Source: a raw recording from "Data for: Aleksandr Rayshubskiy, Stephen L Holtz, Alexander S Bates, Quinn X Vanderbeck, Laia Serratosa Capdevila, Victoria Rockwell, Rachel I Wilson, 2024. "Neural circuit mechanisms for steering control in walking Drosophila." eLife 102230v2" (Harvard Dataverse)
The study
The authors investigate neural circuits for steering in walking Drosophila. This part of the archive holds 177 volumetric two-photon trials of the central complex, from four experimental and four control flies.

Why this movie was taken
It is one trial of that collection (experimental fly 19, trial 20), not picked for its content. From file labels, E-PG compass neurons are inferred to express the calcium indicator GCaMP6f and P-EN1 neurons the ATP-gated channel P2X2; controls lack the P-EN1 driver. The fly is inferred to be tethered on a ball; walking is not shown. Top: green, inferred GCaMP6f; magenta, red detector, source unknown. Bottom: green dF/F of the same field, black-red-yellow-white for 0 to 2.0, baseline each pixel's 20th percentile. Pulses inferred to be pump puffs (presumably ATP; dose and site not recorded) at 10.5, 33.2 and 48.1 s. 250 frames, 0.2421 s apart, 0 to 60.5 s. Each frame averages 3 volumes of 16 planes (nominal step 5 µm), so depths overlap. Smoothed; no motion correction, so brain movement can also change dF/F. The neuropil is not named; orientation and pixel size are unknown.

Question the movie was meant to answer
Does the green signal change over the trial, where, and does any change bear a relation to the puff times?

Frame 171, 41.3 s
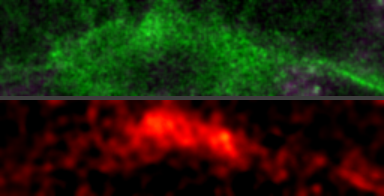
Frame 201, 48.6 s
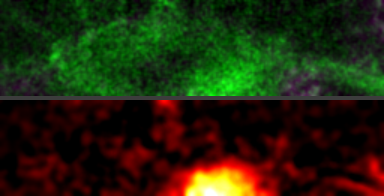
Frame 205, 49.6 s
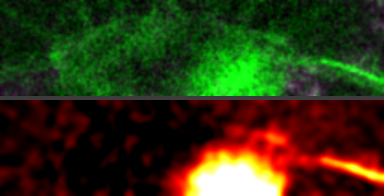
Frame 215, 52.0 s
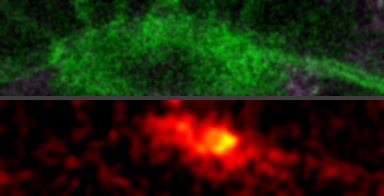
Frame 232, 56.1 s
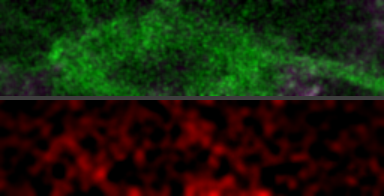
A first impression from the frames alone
After the third puff the bump returns to almost the same crest-and-shoulder position it held before, then stays about 3 s. Seen: the band at 52.0 and 55.2 s closely matches that at 44.7 and 46.7 s in place and elongated shape, and the intense displacement lies between them. The bump returns through the bundle-side arm by 52.0 s, about 4 s after the puff. Inference: the fly may have turned to cancel an imposed heading error, or a stored heading signal outside the E-PG network, such as visual ring input if a cue was present, may have pulled the bump back. A purely recurrent attractor would have no reason to recover its old position. The first puff may be similar: activity was starting low in the far arm at 10.4 s and became very strong there at 14.1 s. The second puff does not fit.

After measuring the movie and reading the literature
Displaced compass signal drifts back toward its start
After one of three puffs in this movie, a fly's brain compass signal was knocked to a new place and slid back near, but not steadily onto, its earlier place; the source paper already describes such returns and links them to corrective turns, which this movie cannot show.

First, what is missing or came out against the claim. Walking is not in these movies, so the decisive test, matching ball turn to bump return, could not be run. Within this trial a return as good follows 33% of displaced pseudo-puffs. In flies 17 and 23 the bump came back no closer to its own pre-puff position than to the positions before other puffs (0.53 v 0.51, 0.78 v 0.82, 0.66 v 0.66); those positions were alike, so a remembered goal and a favoured place cannot be told apart.

E-PG neurons carry a bump of activity that serves as the fly's heading estimate. In fly 19 trial 20 it returned approximately after one of three puffs. Before puff 3 it lay on the crest and bundle-side shoulder (78 +/- 11 image degrees, 44-48 s). It was thrown to the lower bundle-side arm, then slid back through 31 and 43 to 74 degrees at 52.1 s; correlation with the earlier map rose from -0.31 to 0.83. That is real and survives registration.

It did not stay. From 51.8 to 55.4 s it swung between about 25 and 74 degrees, averaging 51, with correlation down to 0.20 between peaks. The longest stay within 22.5 degrees of the 44-48 s mean was 0.73 s; relative to the last second before the puff it was only 0.24 s. The stills chosen lay near the best matches. Depth overlap and oblique projection limit how exactly two positions can be called the same.

The jump itself repeats: 12 of 12 testable puffs in three movies from flies 17 and 23 went to that movie's common landing place, as did two of three here, against 0 of 7 in control fly 01. Close returns that beat nearly all pseudo-puffs followed five of those twelve, one of them weakly displaced, and none of three here or seven in the control, although three control puffs reached similarities of 0.93-0.97.

The source paper already describes this event. Its text and Figure 4 caption say that ATP on P-EN1 dendrites makes the bump jump and that a compensatory turn returned it in 40% of trials. Its Methods say that the bump tends to land in the same place and that controls which happened to jump returned 35% of the time. That closeness shows how little one return says about its cause.

A goal-directed turn remains the leading account, mainly because of the paper's ball data (about 0.45 for this event); undirected turning or coincidence is about 0.25, relaxation 0.15, visual input 0.07. The paper's account needs no heading store outside the compass that directly pulls the bump: a goal downstream and a body turn suffice. Nothing new is left beyond one short, wavering return.

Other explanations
(1) Coincidental turning or passage through a favoured position: same-lag times do as well 26% and random pairs 25%, 33% after conditioning. The band 40-110 deg holds 24% of frames, so it is not favoured at all times. About 0.25.
(2) Relaxation of the network once P-EN1 drive decays, without a turn: predicts reliable return; puff 2 here and the 8.8 s puff of fly 17 trial 24 and 6.9 s puff of fly 23 do not return in the window. About 0.15.
(3) Visual ring input: the paper passages read mention no cue for this experiment, but absence of a cue is not stated. About 0.07.
(4) Brain motion, projection or display: registration keeps the pattern. About 0.03. Remainder unassigned.
A second heading store within the compass is not required by the data: a downstream goal plus a body turn would do.

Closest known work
PMC12279373 (opened in parts): nearest; same experiment and same event type, with ball and DNa02 data. Left over here: only that this one return wavered and stopped short, which is not a new finding. Green et al. 2019 (cited there as origin of the stimulation and compensatory turn; not found in the open search, a check, not opened): per the source, consistent, with less variable delay. PMC10881397 (opened in parts): 90 or 180 deg jumps of a virtual environment often make the fly turn back to its goal; displacement is visual. PMC10881393 (opened in parts): corrective turns to the previous heading after +/-90 deg bar jumps; again visual.

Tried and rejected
Not possible: ball yaw alignment (walking not in the movies); no-puff baseline in fly 19 trial 11 (stripes); calibrated compass angle (ring oblique, lower arc outside field).
Came out against the reading: return above chance in this trial; return specific to own pre-puff position across movies; the 1 s, 0.5-sector style criterion.
Projection, averaging, excerpting: each frame averages three volumes and overlaps 16 depths, so brightness and shape mix depths and fast motion is blurred; foreshortening compresses angles; these can make separate headings look alike and could enlarge apparent closeness, but cannot create the 3.5 s continuous travel. The landing site is cut by the field edge, so jump size is not measured. The supplied stills at 52.0 and 55.2 s fall at or near the excursions toward the old place, and this excerpting made the dwell look steadier than it is. Movement: up to about 2.5 px at 53.3-54.5 s and 3.7 px at 55.4 s, pattern kept after registration. No duplicate frames, negligible saturation of the green panel.
Pseudo-puff nulls are autocorrelated and few (22-53 per movie), so fractions are guides, not p values. My first test without conditioning rewarded persistence. The 49.4 s puff of fly 17 trial 24 is counted among the five returns although its displacement score was weak (minimum similarity 0.17), and it would not meet the below-zero rule applied to its pseudo-puffs.

